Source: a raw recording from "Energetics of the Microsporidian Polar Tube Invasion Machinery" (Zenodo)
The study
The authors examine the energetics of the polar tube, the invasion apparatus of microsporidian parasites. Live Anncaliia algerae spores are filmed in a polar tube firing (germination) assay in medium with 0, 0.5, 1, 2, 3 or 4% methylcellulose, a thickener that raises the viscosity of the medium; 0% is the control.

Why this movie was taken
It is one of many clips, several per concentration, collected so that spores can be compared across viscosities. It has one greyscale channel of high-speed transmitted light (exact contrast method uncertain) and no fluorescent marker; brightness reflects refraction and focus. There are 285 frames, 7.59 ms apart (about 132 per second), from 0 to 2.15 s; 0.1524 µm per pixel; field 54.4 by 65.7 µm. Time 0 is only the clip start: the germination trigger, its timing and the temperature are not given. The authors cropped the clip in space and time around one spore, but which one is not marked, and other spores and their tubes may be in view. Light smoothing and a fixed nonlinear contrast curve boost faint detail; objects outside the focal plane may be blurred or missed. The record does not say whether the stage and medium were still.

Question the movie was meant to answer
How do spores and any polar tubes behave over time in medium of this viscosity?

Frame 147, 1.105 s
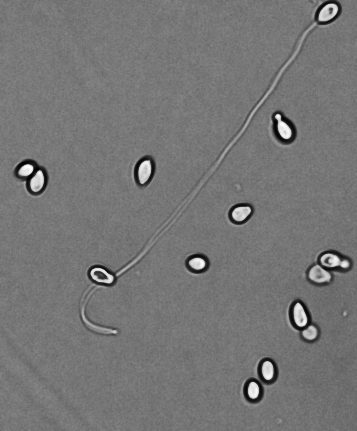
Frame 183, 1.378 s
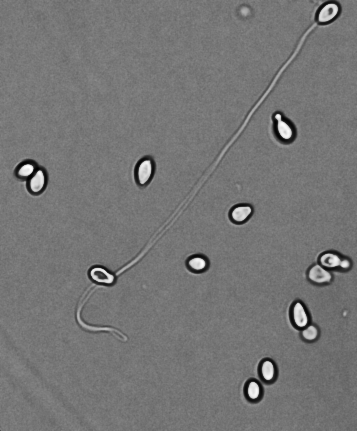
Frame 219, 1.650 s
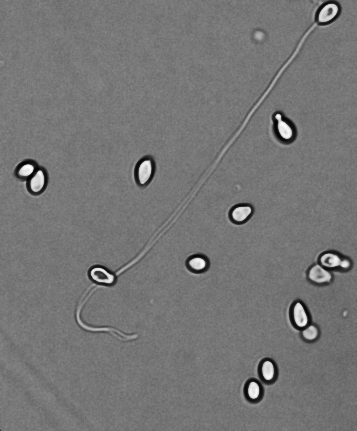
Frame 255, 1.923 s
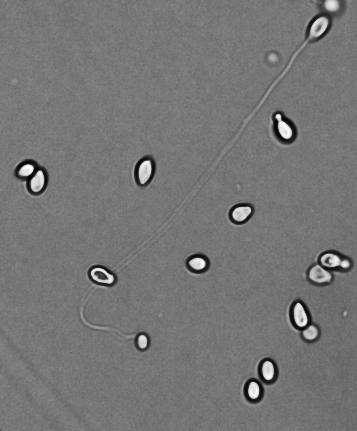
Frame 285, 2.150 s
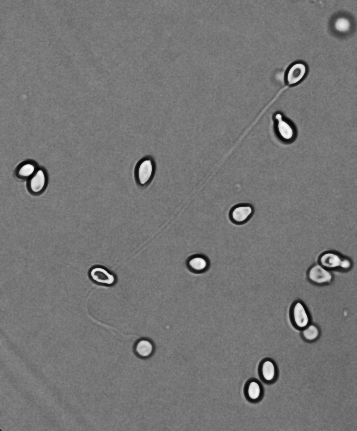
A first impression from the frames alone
The emptied tube shortens after cargo exit, with the spore moving about 10 µm toward it. Seen: the spore moves roughly 10 µm toward the cargo, and the distal hook does not lengthen; its outer bend draws inward by about 1 µm instead. Shortening is therefore probably not confined to the spore end. Established: tube shortening after cargo exit is reported in other microsporidia. Inference: the filled tube may be held stretched by its contents or pressure and relax once emptied. The close timing of droplet appearance, shaft fading and recoil makes cargo exit a candidate trigger.

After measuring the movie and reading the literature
Emptied infection tube recoils once spore lets go
In one parasite spore, and in one of five others checked, the emptied infection tube pulled itself straight and then, as the spent spore came loose, shortened by about a fifth and drew the spore along.

What was not tested comes first. Nothing here cut, held or stretched a tube, and adhesion was not measured, so trigger, force and the role of anchorage remain inference.

The first reader's observation stands. Between frames 243 and 285 the spent spore travels 10.3 um toward the ejected sporoplasm, neighbours hold still to 0.15 px, and the hook does not grow. The shaft shortens by 16-21% by three measures, with about 1% slack to lose beforehand.

The event has an order that the stills hid. The droplet appears at frames 243-245. The shaft fades and its waves are pulled flat while the spore barely moves. Some 45-70 ms after the droplet appears, the spore comes away, waves return, and it is drawn in at about 90 um/s on average. It pauses, backs off by 3 px, which simple recoil does not explain, then creeps in until the clip ends. Flattening before release means that the tube was pulling on an attached spore. The blurred passing body moves about six times more slowly and in another direction.

Waves move inward as in a contracting band, not as if the spore reeled in a stationary tube. This is limited: 4 of 13 fits were not used, the fits overpredict apex movement, and the far part of the shaft hardly moves early on. Shortening of the whole tube, hook included, is therefore not shown.

Could the data handling have made it? Spore position uses single frames and moves 67 px against 0.15 px for neighbours, so cropping, contrast curve and three-frame averaging in the traces cannot have produced it. The view is one focal plane; hidden bowing is unlikely but not strictly excluded. Fading brightness may be exaggerated by the contrast curve.

Of five other clips, all show fading and straightening or inward pulling, judged by eye. One repeats the sequence, with a spore torn from its neighbour and 19% shortening. Three shorten by only about 6%, 3% and 1% or less, and one could not be measured. So the large recoil is 2 of 6, both in 1% medium.

The nearest paper opened, PMC7526891, measured 3% shortening in this species and 24% in E. hellem, distributed along the tube, and noted wave flattening. The source paper's searched passages do not mention it. Frixione 1992 could not be opened. What is left as new is the size and order of events in two A. algerae tubes. That attachment explains the published 3% is a suggestion only: stronger contraction could equally be what frees the spore. Comparing adhesive and non-adhesive slides would decide.

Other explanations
1. Tube retracts into the spore: unlikely (5-10%). Shaft waves move with the spore rather than staying put, though waves are not material labels.

2. Missing length hidden out of plane: unlikely (5%). The spore stays sharp; hiding 10 um of a 49 um chord by tilt would raise one end by about 30 um, and a single bow would need more than 10 um (geometry, inference). No such defocus is seen. No z-stack exists to prove it.

3. Spore pushed by the blurred ball behind it, or carried by flow: unlikely (5%) as main cause. Both floating bodies move about 0.7 px per frame, down and to the right; the spore moves left and down at a mean 4.4 px per frame, about six times faster. A push would buckle the shaft first; it straightens first. The ball could still have helped dislodge the spore.

4. Tube slides past the second spore into the hook: excluded as main cause; a 10 um gain would be obvious and the hook changes by under 1 um.

5. Straightening only, with constant arc length: excluded. Slack before exit is about 1% or less, against 10 um lost.

6. Stage or crop drift: excluded.

7. Against the anchorage idea: stronger contraction may itself tear a spore loose, so loose spores would be an effect and not a cause of large shortening. Not excluded, and about as likely as anchorage.

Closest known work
Nearest: PMC7526891 (opened in passages; Jaroenlak et al. 2020). Same: the tube shortens after cargo exit, measured after 3 s with n=20 per species: 3% in A. algerae, 24% in E. hellem, 5% in E. intestinalis (Fig 4f,g). In E. hellem shortening is distributed and not retraction into the spore, with segments contracting at slightly different times (S6 Video). In A. algerae the wave amplitude falls as cargo emerges. It used poly-L-lysine-coated slides. Left as new: two A. algerae tubes that shorten by about a fifth, with a taut phase, spore detachment and recoil in that order; not described in the passages read.

Frixione et al. 1992: cited there for A. algerae shortening and wave flattening; not available, not opened, and may already contain this.

PMC10931468 (opened in passages; V. necatrix): the tube shortens after cargo emergence; proposes a wall that stretches for cargo and contracts afterwards. Different species; no spore release in the passages read.

PMC10468886 (opened in passages): review stating rapid shortening once sporoplasm is released.

PMC10381864 (opened in passages): PTP1 described as elastic with high tensile strength.

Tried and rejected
First apex finder caught the floating ball before frame 244, giving false short lengths; only its frames from 246 on are used. Single-kink tracking locked on wrong kinks; replaced by affine registration, in which 3 of 13 pairs fell on a wrong branch and a fourth was left out as weakest. Path tracing at frames 263-279 gave spurious waves, as did the 61-62 um traces in 1% spore 8 at frames 188-192. In 4% spore 3 the end point changed between frames, so its 30.5 to 27.8 um is not counted. The fixed-level trace in 0% spore 10 also changed end point and is not counted. The 120 um/s peak speed in my first version is withdrawn.

